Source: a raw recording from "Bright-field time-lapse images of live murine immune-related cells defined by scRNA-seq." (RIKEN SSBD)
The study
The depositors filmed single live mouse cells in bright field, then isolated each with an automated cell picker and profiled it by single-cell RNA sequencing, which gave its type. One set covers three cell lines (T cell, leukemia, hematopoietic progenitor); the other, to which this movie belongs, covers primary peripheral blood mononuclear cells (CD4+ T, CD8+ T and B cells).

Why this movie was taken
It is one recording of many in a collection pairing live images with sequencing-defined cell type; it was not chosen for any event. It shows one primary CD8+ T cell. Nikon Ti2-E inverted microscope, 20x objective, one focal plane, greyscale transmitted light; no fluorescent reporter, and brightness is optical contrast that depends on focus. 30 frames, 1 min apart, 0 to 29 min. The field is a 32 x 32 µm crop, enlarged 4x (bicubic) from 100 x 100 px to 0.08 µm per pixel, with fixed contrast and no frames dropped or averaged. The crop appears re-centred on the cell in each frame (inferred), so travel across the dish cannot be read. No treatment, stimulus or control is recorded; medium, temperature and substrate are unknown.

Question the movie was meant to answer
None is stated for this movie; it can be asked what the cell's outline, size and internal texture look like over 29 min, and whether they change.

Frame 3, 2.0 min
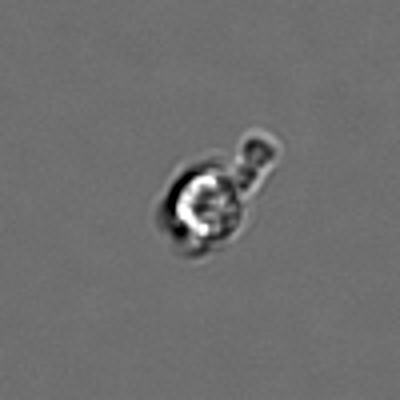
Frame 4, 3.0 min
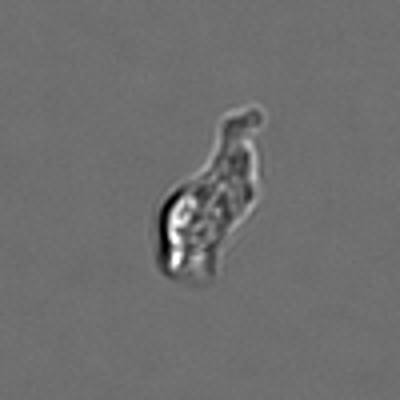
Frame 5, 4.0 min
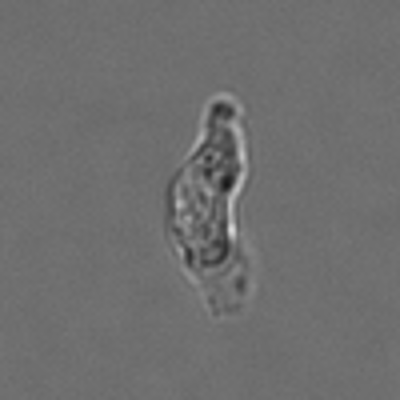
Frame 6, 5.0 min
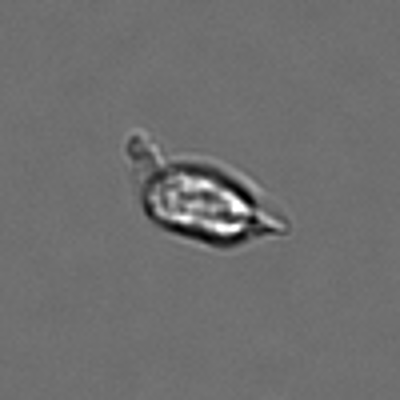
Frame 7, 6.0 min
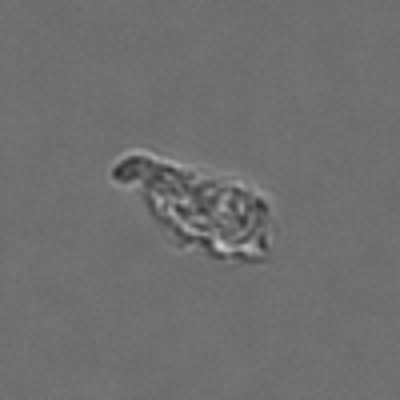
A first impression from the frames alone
The cell axis swings smoothly one way for about 4 min, then back for about 6 min. Seen: in rough estimates by eye, the process points at about 45° at 2 min, 60° at 3, 80-90° at 4, 140-150° at 5 and 6, 140° at 7, 95° at 8, 50° at 9, 25-30° at 10 and 11, and 15° at 12. The notes treated these turns one at a time; together they form one ordered sweep of roughly 100° followed by a return of roughly 135°. Inference: such order suits one persistent process, probably a uropod, better than a new process at a random site each minute, so it strengthens the stalk-continuity argument. The cell could be steering along a curving path or pivoting about a tethered tip. The jump between 4 and 5 min is large, and replacement between frames is not excluded.

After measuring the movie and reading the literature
A killer T cell's tail tracks its S-shaped path
In one mouse CD8+ T cell, a path recovered from faint camera texture in the background shows an S-shaped crawl of about 160 micrometres, and the cell's knobbed stalk swung one way and back because in 11 of 12 frames it pointed away from the direction of travel, as a T cell's tail normally does.

A migrating T cell has a broad front and a narrow tail, the uropod. The first reader saw the stalk of one CD8+ cell swing one way and back, and could not tell steering from a pivot because each frame is re-centred on the cell. Three limits come first: there is one cell with this sweep, no dish-fixed reference, and no frames closer than 1 min.

The swing is real. The process angle rises from 42 to 155 degrees over frames 3-7 and falls to 10 by frame 13, stable across five segmentation settings. Shuffled angles are rarely as smooth (p=0.0005). The window was picked by eye, however; across frames 1-14 persistence of turning disappears, though smoothness does not.

The crop hides travel, but faint background texture remains. It belongs to the camera, since two plates share it, so it gives the path in camera coordinates. Closure is perfect over 1,145 frame triples, but only five involve frames 1-10. For those, interleaved halves of the background give the same shift in 13 of 13 steps, and 0 of 100 wrong pairings pass. The path is an S: up-left, a sharp 115-degree turn at frame 3, a leftward curve, a rightward curve, then a stop. Speed averaged 13.6 um/min, then about 1 um/min once round. Stage movement could mimic travel, but it would have to follow the cell's axis and end as the cell rounds.

The stalk points backwards along this path within 30 degrees in 11 of 12 frames; frame 3 misses by 81. Autocorrelated random series rarely do as well (p<0.001). The tip moved at least 4.5 um every minute, so a long-lived tether is unlikely. The swing is therefore mostly the bends of the path. The axis turn matches the next heading change, but sampling cannot say whether front or rear leads.

That order proves one persistent stalk is only partly supported. A random new site each minute is rejected; a tail re-formed at the rear of a smoothly steering cell would look the same. Uropod identity is inferred from shape and position.

Repetition is weak. None of five other movies shows a sweep. In two other CD8+ cells the backward-pointing test fails (4 of 13 and 5 of 8 frames within 60 degrees), and only undirected axis-path alignment, chosen afterwards, beats chance. plate5_76 moves nearly straight even while round, by flow or stage motion.

Cropping and re-centring cannot make the swing, because they do not rotate the cell; enlargement adds no detail, and no frames were averaged. Sampling at 1 min hides any retraction between frames.

The record reports none of this and no paper was found. The behaviour is ordinary: uropods mark the T cell migration axis (PMC2808253), and neutrophils often steer an existing front (PMC8595366). What remains is one described example and a way to recover camera-frame paths from re-centred crops.

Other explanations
1. Pivot about a tethered tip: the tip moves 4.5-20 um each minute with the centroid. About 3%, allowing for stage error; attachments under 1 min remain possible.
2. Process re-formed each minute. At random sites: against it, shuffles and heading alignment; <3%. Always at the rear: not excluded, 20%, and compatible with steering.
3. Passive drift or spinning. Against: curved path at 5-19 um/min, front and rear agree with heading, motion stops on rounding. For: plate5_76 travels nearly straight at about 10 um/min (net/path 0.98) even while round, from flow or stage motion. 5%.
4. Stage motion read as cell motion. For: the texture is camera-fixed, and plate5_76 could be an example. Against: shifts are a few raw px in the static CD4+ cell and in this cell's round phase; stage wander would have to follow the cell's axis and end as it rounds. 5%.
5. Segmentation or eye error: five settings agree. <1%.

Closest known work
Nearest: PMC2808253 (opened, passages): migrating T cells have a lamellipodium in front and uropod behind; without microtubules they turn often and lack a stable uropod 'which could dictate the axis of migration'. Same: the tail marks the migration axis. Differs: CCRF-CEM cells and human lymphoblasts, drugs. Left as new: only this description of one primary mouse CD8+ cell, not a new phenomenon.
PMC8595366 (opened, passages): says polarized neutrophils often steer their original front to make a U-turn instead of repolarizing. Differs: neutrophil-like cells, stimulation.
PMC10562802 (opened, passages): naive human CD4+ T cells polarize and migrate randomly with CCL21. It cites Valignat 2014 on passive steering by 'wind vane' uropods, which was not found or read.
PMC7850500 (opened, passages): model in which curved path segments accompany turning of the cell axis; theory only.

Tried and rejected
First registration with a 40-px limit gave false peaks for several fast steps; widened to 88 px. The closure result alone says little about frames 1-10, so split-background, second-band and wrong-movie tests were added. Shared texture between plates ruled out a dish-fixed reference. 'Farthest point from centroid' chose the front in frame 1, so frame 1 was set by hand to 15 degrees; it enters only the outgoing test and the frames 1-14 tests. In plate8_15 the longest protrusion is often the broad front; the polar test fails, and the axial error was chosen after seeing this. Simple permutation overstates significance for smooth series, so autocorrelated surrogates were used. plate3_67 and plate4_26 were not opened.

